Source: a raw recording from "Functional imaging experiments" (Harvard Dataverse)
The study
27 tethered Drosophila, each expressing GCaMP6s and tdTomato in one type of mushroom body output neuron (MBON03, MBON04 or MBON22), were imaged by two-photon microscopy in five 5-min trials: alone, before, during, and 1 h and 2 h after a second fly entered the arena. Flies were single- or group-housed (inferred from file labels).

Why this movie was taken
It is the first, control trial of one group-housed female, head-fixed on an air-supported ball, alone, 10 min after mounting. No timed stimulus; walking is not shown. One plane of MBON03 (MBON-beta'2mp) neurites, in three panels of one field: top, green, GCaMP6s (calcium); middle, GCaMP6s dF/F, black (0 or less) to pale yellow (1.5 or more), F0 being each pixel's 20th percentile in this movie, with dim pixels damped; bottom, magenta, tdTomato, calcium-insensitive. 300 frames, 1.00 s apart, each the mean of 8 raw frames, aligned on tdTomato and smoothed; edges exposed by alignment are filled by reflection. 0.311 µm/pixel; orientation unknown. Focal drift, deformation and bleaching are uncorrected, so changes shared with tdTomato may not be calcium. The authors excluded the first minute from analysis. Nobody chose this recording for what it shows; it may be uneventful.

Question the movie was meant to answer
How does MBON03 calcium behave over 5 min in a fly with no second fly present, as a baseline for the later trials?

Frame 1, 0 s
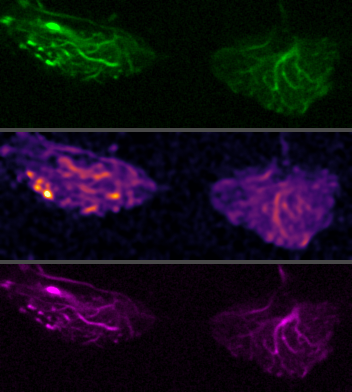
MBON03 is a glutamatergic mushroom body output neuron, normally one per hemisphere. From other work, its dendrites fill the β'2m and β'2p layers of the horizontal β' lobe, collecting cholinergic input from α'/β' Kenyon cells, while PAM dopamine neurons adjust those synapses with experience. Its axon carries the result to crepine and superior medial neuropil outside the lobe (PMC4273437); activating a set of neurons that includes it drives avoidance (PMC4416108). Here the two branched arbors facing each other across an unlabelled gap are probably the pair from the two hemispheres, flanking the midline. The beads at the edge of one arbor could be axonal varicosities or branches cut in cross-section.

This trial asks how much calcium MBON03 carries with no companion present.

At the start, both arbors sit above their own low-level baseline: dF/F is modest through the fine neurites, higher along several thicker branches, and strongest in the beads, so the elevation is shared but uneven. The thick, oval profile that is very bright in both GCaMP6s and tdTomato has little dF/F, so its brightness mostly reflects the amount of reporter in a thick neurite. The start of laser scanning itself is a likely contributor, because this fly's other four trials, taken up to hours later, also open with both arbors raised; a lasting after-effect of mounting fits that less well. Because F0 spans the whole movie, later bleaching or focal drift would also make this start look high.

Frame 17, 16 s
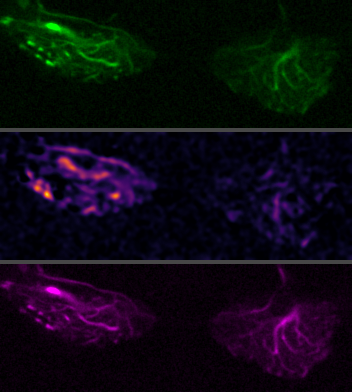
Calcium in the MBON03 pair climbs for a second or two after scanning starts, then drains steadily toward its baseline. GCaMP6s relative to tdTomato peaks at 1-2 s, about 50% above baseline in the beaded arbor's fine neurites and 60% in the fan-shaped arbor. It falls to about 20% by 11-12 s, rebounds a little in both arbors at 13 s and is within about 10% of baseline by 16 s. In the fan GCaMP6s dims far more than tdTomato, so this is mostly a real calcium drop rather than bleaching or focus. The same rise and decline over about 20 s opens this fly's other trials, so the laser's onset, through light, heat or arousal, is a likelier trigger than a spontaneous change of internal state. The spread through fine neurites on both sides does suggest a shared influence, perhaps through Kenyon cells; the last fall, within about 3 s, fits GCaMP6s clearing after firing slows.

The beaded arbor keeps patches at 16 s, but these need not be local activity: the same pattern appears at 0, 5, 8 and 16 s and changes at 3, 11 and 13 s, as tdTomato beads and branches also rearrange. My opening reading of strongest calcium in the beads was therefore probably shaped by tissue movement. The diffuse signal is the safer guide.

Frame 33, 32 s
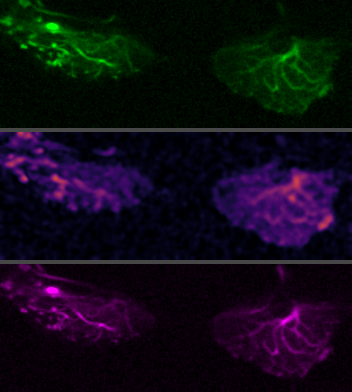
The MBON03 pair stays near its lowest calcium until about 24 s, then becomes active again. The fan-shaped arbor is almost silent at 21 s, gains a faint diffuse signal by 27 s, eases slightly at 29 s and brightens through its whole fine mesh at 32 s; the beaded arbor's diffuse signal also rises, though less. tdTomato shows no matching brightening, so calcium entry, probably from renewed Kenyon cell excitation, best explains the rise. Recovery after the trough also argues against bleaching as the cause of the earlier fall.

The tissue shifts again at 27 and 32 s, as tdTomato branches rearrange, so the hottest branches and the edge spot may be partly displacement. At 29 s, however, the beaded arbor is back in its 24 s arrangement while diffuse calcium remains higher, which separates activity from position. Shifts and calcium rises tend to coincide, so a bout of body movement could accompany both, but walking is not shown.

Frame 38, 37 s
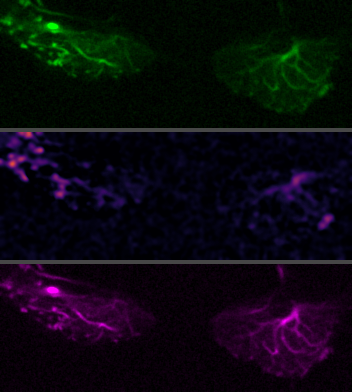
The MBON03 pair drops out of its active state, and calcium falls back to near this trial's floor in both arbors. The diffuse signal is already weaker at 33 s and almost gone from the beaded arbor by 34-35 s; the fan-shaped arbor fades more gradually, keeping only its main branch and edge spot by 37 s. The tissue is back close to its 32 s arrangement at 37 s, with similar tdTomato, so this matched pair shows a real calcium fall. Shared excitation, probably from Kenyon cells, seems to have lapsed after a rise lasting only seconds, leaving GCaMP6s to unbind.

The beads do the opposite, flaring to a peak at 35 s, but tdTomato branches rearrange over the same seconds and the flare subsides as they return. Displacement is therefore the likelier cause than local axonal calcium. Because this largest flare accompanies falling diffuse calcium, the link I suggested between tissue shifts and calcium rises is weaker than I implied.

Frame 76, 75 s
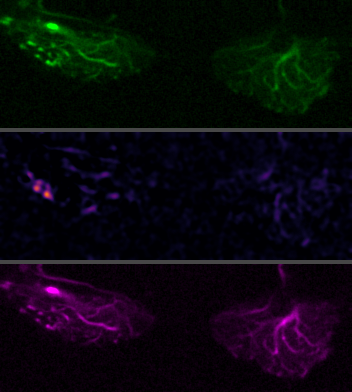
The MBON03 pair goes through repeated bouts of calcium, returning close to its floor near 40, 52 and 75 s. Both arbors rise together to a first bout at 43-46 s and fade by 52 s. In the next, stronger bout the beaded arbor's fine neurites climb first, at 54-56 s, while the fan-shaped arbor is only weakly active; the fan then catches up, and both peak at 58-59 s, about 30% above their floor, before fading together by 63-64 s. A weaker bout at 70-71 s is larger in the fan. The tissue holds much the same arrangement through the second bout, with similar tdTomato, so most of this is real calcium change. At 69 s the tissue is back in its 37 s arrangement, yet both arbors carry more diffuse calcium, so activity rises in either position.

The two sides therefore share their bouts without being locked together: one can lead by 2-3 s or rise further. My "shared drive" needs qualifying; common Kenyon cell input may be weighted differently on each side, or the plane may cut different parts of each arbor.

The hot beads stay bright at 75 s without diffuse calcium, again pointing to displacement.

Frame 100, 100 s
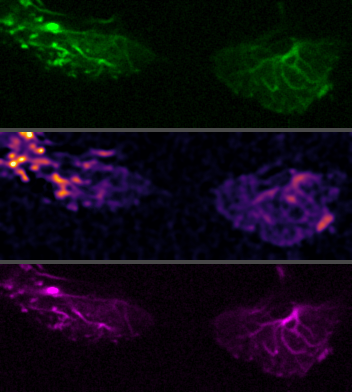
The MBON03 pair stays quiet until about 84 s, apart from a faint rise in both arbors near 80 s, then resumes bouts of calcium. Diffuse GCaMP6s signal builds from 87 s to a bout at 90-91 s, about 25% above floor in the fan-shaped arbor and 15% in the beaded one, and the fan is back at its floor by 97-99 s. The tissue at 91 s is in its 83 s arrangement with similar tdTomato, yet both arbors carry more diffuse calcium, so that rise is real.

The strongest bout of this interval then starts abruptly at 100 s: within about a second the fine mesh of both arbors rises to some 30% above floor. The tissue had already shifted at about 96 s and stayed there with the meshes quiet, so movement and calcium separate cleanly here. The fan's edge spot and the newly positioned beads were hot before the bout, so part of their dF/F is displacement. But the beads' GCaMP6s also rises relative to their tdTomato at 100 s, by roughly 15%, so they probably carry real calcium too, perhaps as axonal varicosities driven by the same excitation. Without a companion, MBON03 remains intermittently active.

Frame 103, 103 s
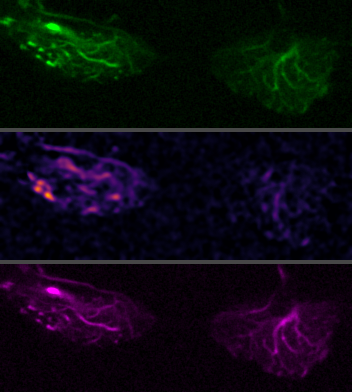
The MBON03 pair comes out of its active bout, and calcium falls in both arbors. The fine meshes stay bright through 101 s, about 30% above floor. By 103 s the fan-shaped arbor is down to roughly 13% and still falling, while the beaded arbor has dropped to 15-17%. tdTomato still marks well-filled arbors, so most of this is calcium. The tissue jumps to a new arrangement between 101 and 102 s, so that one-second step probably combines a change of sampled neurites with falling calcium. The further fall in the fan afterward, with the branches nearly still, fits GCaMP6s unbinding as shared excitation lapses.

The beaded arbor levels off at 102-103 s while the fan keeps falling, which could mean its neuron is released from excitation more slowly. The evidence is weak: the long edge branch and several inner branches stand out in tdTomato too, so displacement contributes. The hot outer beads vanish with the shift, so their loss cannot test whether they carry real calcium.

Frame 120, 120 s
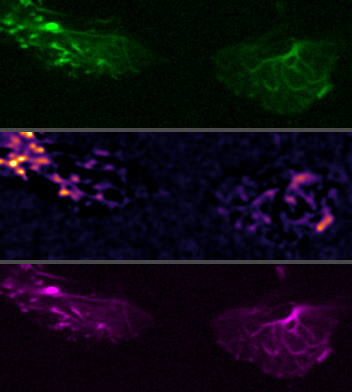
The MBON03 pair finishes its fall and then has another bout, stronger in the beaded arbor. At 104-105 s the fan-shaped arbor is at its floor and the beaded arbor's fine neurites are down to some 8%; calcium then climbs again, peaking at 107-110 s at about 25% in the beaded arbor and about 15% at 108 s in the fan. Both are at their floor by 113-114 s. A weaker rise follows at 116-118 s, again larger in the beaded arbor. The bout at 108 s comes as the tissue shifts, but the tissue takes a similar arrangement at 120 s with the fine meshes nearly dark, so the diffuse signal at 108 s is calcium rather than position. tdTomato shows much the same branches at 103, 106, 114 and 117 s, so the fall and the later rise are real too.

The shared timing fits common excitation, and the unequal size again suggests that the two sides are driven, or sampled, unequally. The beads and thicker branches that remain at 114 s without diffuse signal are probably displacement.

At 120 s the hot outer beads, the fan's main branch and its edge spot brighten in tdTomato too, with dark gaps between branches, and GCaMP6s relative to tdTomato stays near its floor, so this is not a calcium bout.

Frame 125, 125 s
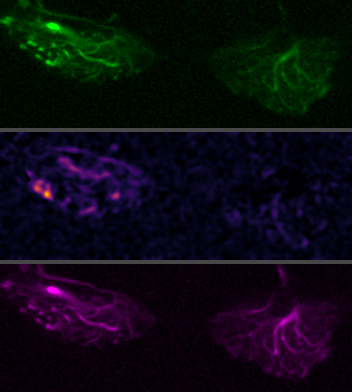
The MBON03 pair touches its floor at 121-123 s and begins to rise again by 125 s. The rise is small and appears on both sides: GCaMP6s relative to tdTomato gains roughly 10% in the fine mesh of each arbor between 122-123 and 125 s. The beaded arbor starts slightly higher, so its fine neurites and thicker branches are the more visible, while the fan-shaped arbor gains only a faint trace along a few branches. Similar gains fit a shared, still weak excitation better than one neuron acting alone. Between 124 and 125 s the tissue is almost still and tdTomato steady, so this last step is probably calcium.

Most of the larger change before that is movement. The tissue slides back from its 120 s arrangement over 121-124 s, and tdTomato branches rearrange with it. The hot outer beads, the fan's main branch and its edge spot fade together as this happens, supporting the reading that 120 s was not a whole-arbor bout. The long edge branch and the bead cluster stand out in tdTomato as well, so their dF/F remains a poor measure of activity.

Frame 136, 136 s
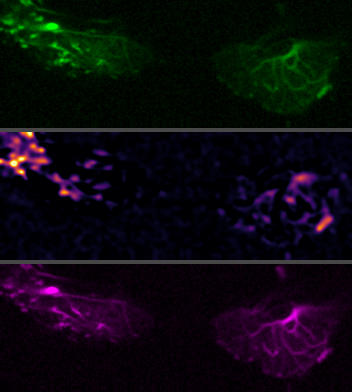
The MBON03 pair shares a brief calcium bout, then falls to its floor and has not clearly left it by 136 s. Diffuse GCaMP6s signal fills the fine neurites of both arbors at 126-127 s, about 24% above floor in the beaded arbor and 16% in the fan. The fan-shaped arbor is nearly back at its floor by 129 s and the beaded arbor about a second later; both reach their lowest at 133 s. The branches still visible in the fan at 129-130 s stand out in tdTomato and are mostly position. The tissue at 132 s is close to its 125 s arrangement with similar tdTomato, yet the beaded arbor's weak diffuse calcium is gone, so excitation, probably from Kenyon cells, really has lapsed.

The return of hot signal at 134-136 s is mainly displacement. The tissue at 134 s resembles its 127 s arrangement, but the fine neurites stay dark, and at 136 s tdTomato again marks the fan's main branch and edge spot. This matched pair also tests the beads: their GCaMP6s relative to tdTomato is some 15% lower at 134 than at 127 s, in step with the fine neurites. The beads therefore gained real calcium during the bout, on top of a bright resting signal set by position.

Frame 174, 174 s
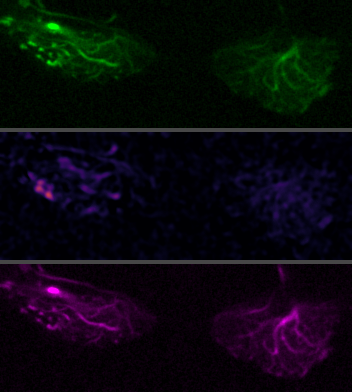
The MBON03 pair sinks to a deep calcium floor, then starts a new bout near 170 s. Both arbors are low from 141 s and lowest at 145-146 s, when the fine meshes are almost empty of dF/F. From then to 169 s only small rises interrupt the quiet, near 153 and 163 s, together on both sides. The bout that follows begins in the fan-shaped arbor: its mesh brightens at 170-171 s while the beaded arbor stays low, and peaks at 173 s, about 25% above floor. The beaded arbor's fine neurites join more weakly, at about 16%, and both are already falling by 174 s. tdTomato shows a similar branch arrangement and brightness at 142 and 174 s, so the difference is probably real calcium entry, again most simply from shared but unequal Kenyon cell input. Lapsed excitation or stronger inhibition could each produce the long lull.

Most of the hot signal before that is displacement. The tissue alternates between two arrangements: outer beads and the fan's edge spot stand out at 149 and 168 s, the inner bead cluster and long branches at 155 and 161 s, all with little diffuse signal. The bead cluster's dF/F alone is therefore a poor guide to activity here.

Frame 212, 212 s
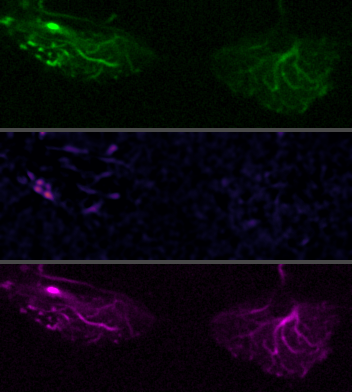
The MBON03 pair alternates between modest calcium bouts and near-floor levels, and either side can be the more active. After the 173 s bout the fan-shaped arbor reaches its floor by 182-185 s, while the beaded arbor shows a weak rise at 181 s. At 193-194 s the fan leads, with diffuse signal through its mesh near 20% above floor and only about 10% in the beaded arbor; tdTomato-matched moments lack this signal, so it is more than tissue movement. At 199-200 s the balance reverses: the beaded arbor's fine neurites and branches carry a modest rise of about 13% while the fan stays dark. At 205-206 s both arbors are raised together, by roughly 20-25%, and both fall close to their floor by 210-212 s.

The tissue holds much the same arrangement, with similar tdTomato, at 174, 187, 199 and 212 s, and another at 180 and 206 s. The 199 s activity and the stronger 206 s bout therefore mostly reflect calcium entry, probably from Kenyon cell drive weighted differently on each side.

Within these matched arrangements the inner bead cluster peaks at 199 s and the outer beads are hotter at 206 than 180 s, also relative to their tdTomato, so the beads carry real calcium on top of displacement.

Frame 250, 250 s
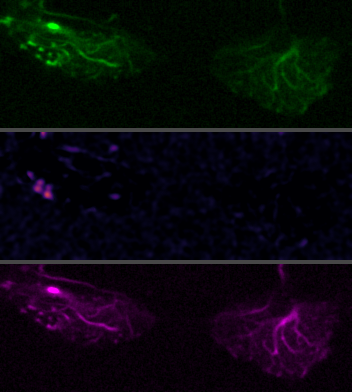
The MBON03 pair has three calcium bouts in quick succession, then returns to its floor by 249-250 s. The first belongs mainly to the fan-shaped arbor: its mesh rises from 214 s to about 30% above floor at 216-219 s, while the beaded arbor's fine neurites reach only 10-15%. Both are quiet again at 223-224 s. The second is shared and abrupt: at 226 s the fan's mesh leaps to about 33% within a second and the beaded arbor climbs with it, staying near 30% until 230-231 s; both are low by 233-234 s. A third, broader bout raises both arbors by 20-25% from 237 to 244 s. The tissue holds much the same arrangement at 212, 225, 231, 237 and 250 s with similar tdTomato, so these rises are real calcium entry, probably from Kenyon cell drive that is shared but unequal.

The hot outer beads, main branch and edge spot at 218 and 244 s are largely displacement, with tdTomato rearranged alike. The fan's mesh is nevertheless filled at both times, unlike at 120 s in a similar arrangement, so a real bout underlies the displaced pattern. The beads' GCaMP6s relative to tdTomato is higher at 231 and 237 s than at 212 or 250 s, in step with the fine neurites, supporting some real bead calcium; their persistence at 250 s again shows a positional part.

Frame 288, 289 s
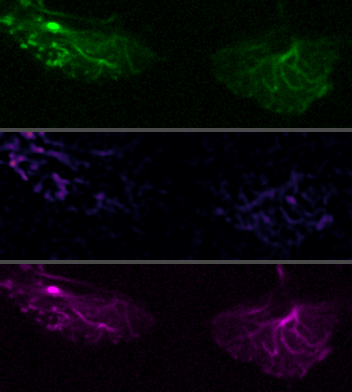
The MBON03 pair keeps producing brief calcium bouts, some shared and some nearly one-sided. Both arbors are raised at 255-258 s, the beaded arbor by about 30% and the fan-shaped arbor by about 20%. The beaded arbor then acts almost alone at 263-264 s, at 20-30%, while the fan stays near its floor; the tissue and tdTomato at 263 s closely match the quiet state at 250 s, so this is real calcium entry. The fan has its own weak bout near 272 s, about 20% through its mesh, and the beaded arbor another near 277 s while the fan falls silent. Both rise together once more at 285-287 s and are fading at 289 s. Shared excitation with unequal weighting, probably from Kenyon cells, remains the simplest account, and the sides swapping within seconds fits poorly with a fixed difference in strength.

The intense outer beads at 256 s partly reflect displacement, since tdTomato branches rearrange and the fan's edge spot stands out, but the beads' GCaMP6s relative to tdTomato is raised as well, in step with the shared bout.

Without a companion, this baseline is neither silent nor steady: calcium still comes in brief, partly coupled bouts. They are comparable in size to those near 91-127 s, so neither bleaching nor fading drive has suppressed them. tdTomato in the beaded arbor has dropped since the start, so exact levels there are less certain.

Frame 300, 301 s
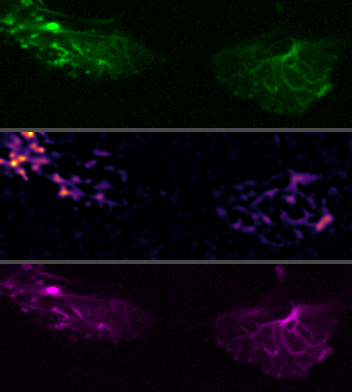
The MBON03 pair ends the trial in shared, modest activity. Diffuse GCaMP6s signal fills the fine neurites of both arbors from 290 to 293 s, about 20% above floor, and eases by 294-296 s, though not to the floor. The tissue stays nearly still with similar tdTomato at 291, 293 and 295 s, so this is real calcium entry and partial clearance, most simply from a brief pulse of shared Kenyon cell drive. At 297-298 s calcium rises again: the beaded arbor's fine neurites reach about 30% and the fan-shaped arbor's mesh fills more weakly, at 15-19%. Bleaching has not hidden such bouts.

The hotter signal afterward is less trustworthy. By 299-301 s the tissue has shifted: the hot outer beads and the fan's main branch and edge spot, separated by dark gaps, stand out in tdTomato and largely reflect displacement. Some calcium from the preceding bout probably remains in the beaded arbor, while the fan's mesh is falling. The trial's brightest final pattern is therefore not evidence of peak activity; seconds-long, partly coupled bouts remain the better baseline description.

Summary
From other work, MBON03 dendrites collect α'/β' Kenyon cell input in β'2m and β'2p, at synapses dopamine can adjust, and its axon passes the result on to influence approach and avoidance. Here two arbors, probably the pair from both hemispheres, carried seconds-long calcium bouts without a companion. Both peaked at 1-2 s, about 50-60% above floor, and drained to their floor by 20-22 s. About twenty smaller bouts followed, mostly up to 30-35% above floor, each lasting some 4-5 s at half height and arriving irregularly, roughly every 12 s. The clearest shared ones came near 32, 45, 58, 91, 100, 108, 126, 173, 206, 226-231, 237-244, 257, 286 and 290-293 s. The longest lull ran from about 141 to 169 s and was deepest at 145 s. The two fine meshes rose and fell largely together (correlation 0.65-0.75, no lag), but either could dominate. Intermittent, unequally weighted Kenyon cell drive is my guess at the cause; release from GABAergic MBON11, which synapses on MBON03 dendrites (PMC7909955), is an alternative. The tissue also moved repeatedly, producing hot branches and beads that need not report calcium.

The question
The movie answers it partly. In this fly, baseline MBON03 calcium is neither silent nor steady: it rises in brief, partly coupled bouts and returns near a floor. Frames in matched positions show this best: 83 against 91 s, 97 against 100 s, and 212 against 231 and 250 s. The near-identical hot patterns at 120 and 136 s, with quiet fine meshes, show how position alone can mimic activity. The large opening elevation recurs in all five trials of this fly, so it is probably tied to the start of laser scanning and should not count as baseline. Later bouts are no weaker than mid-trial ones, so there is no clear decline after the first minute. Movement, loss of tdTomato signal (about 14% in the fan's mesh and nearer 40% in the beaded arbor's, so more than bleaching alone) and a movie-specific F0 limit absolute levels, and one fly without walking data cannot establish a typical baseline or its cause.

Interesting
1. The two sides are unequally active, in both directions: the beaded arbor leads or acts nearly alone at 56, 107, 199, 264 and 277 s, the fan at 171, 193, 216 and 272 s. The difference repeats across separate parts of each arbor, so I am fairly confident of it, but not of its origin. It could mean side-specific Kenyon cell, dopamine or inhibitory input, or different depths of each arbor. Volumetric imaging of both neurons, then one-sided Kenyon cell silencing, would test it.

2. The tissue returns to a few positions again and again, some twenty times, on both sides at once. Recurring posture, proboscis or gut movements could cause this. I am confident of the recurrence and unsure of the cause. Once position is matched, these shifts show no consistent relation to calcium. Body and proboscis video with fast volumetric imaging could identify them and show whether bouts accompany a particular movement.

3. The beads carry calcium that follows the fine mesh: relative to tdTomato they rise with it at 100, 127, 206, 231 and 256 s, and fail to rise at 35, 120 and 136 s, when they merely look hot. If they are axonal varicosities, dendritic drive may be reaching the output sites, as seen with odours (PMC4416108). I am moderately confident of the shared signal, less of the beads' identity. Tracing and presynaptically tethered GCaMP would test it.

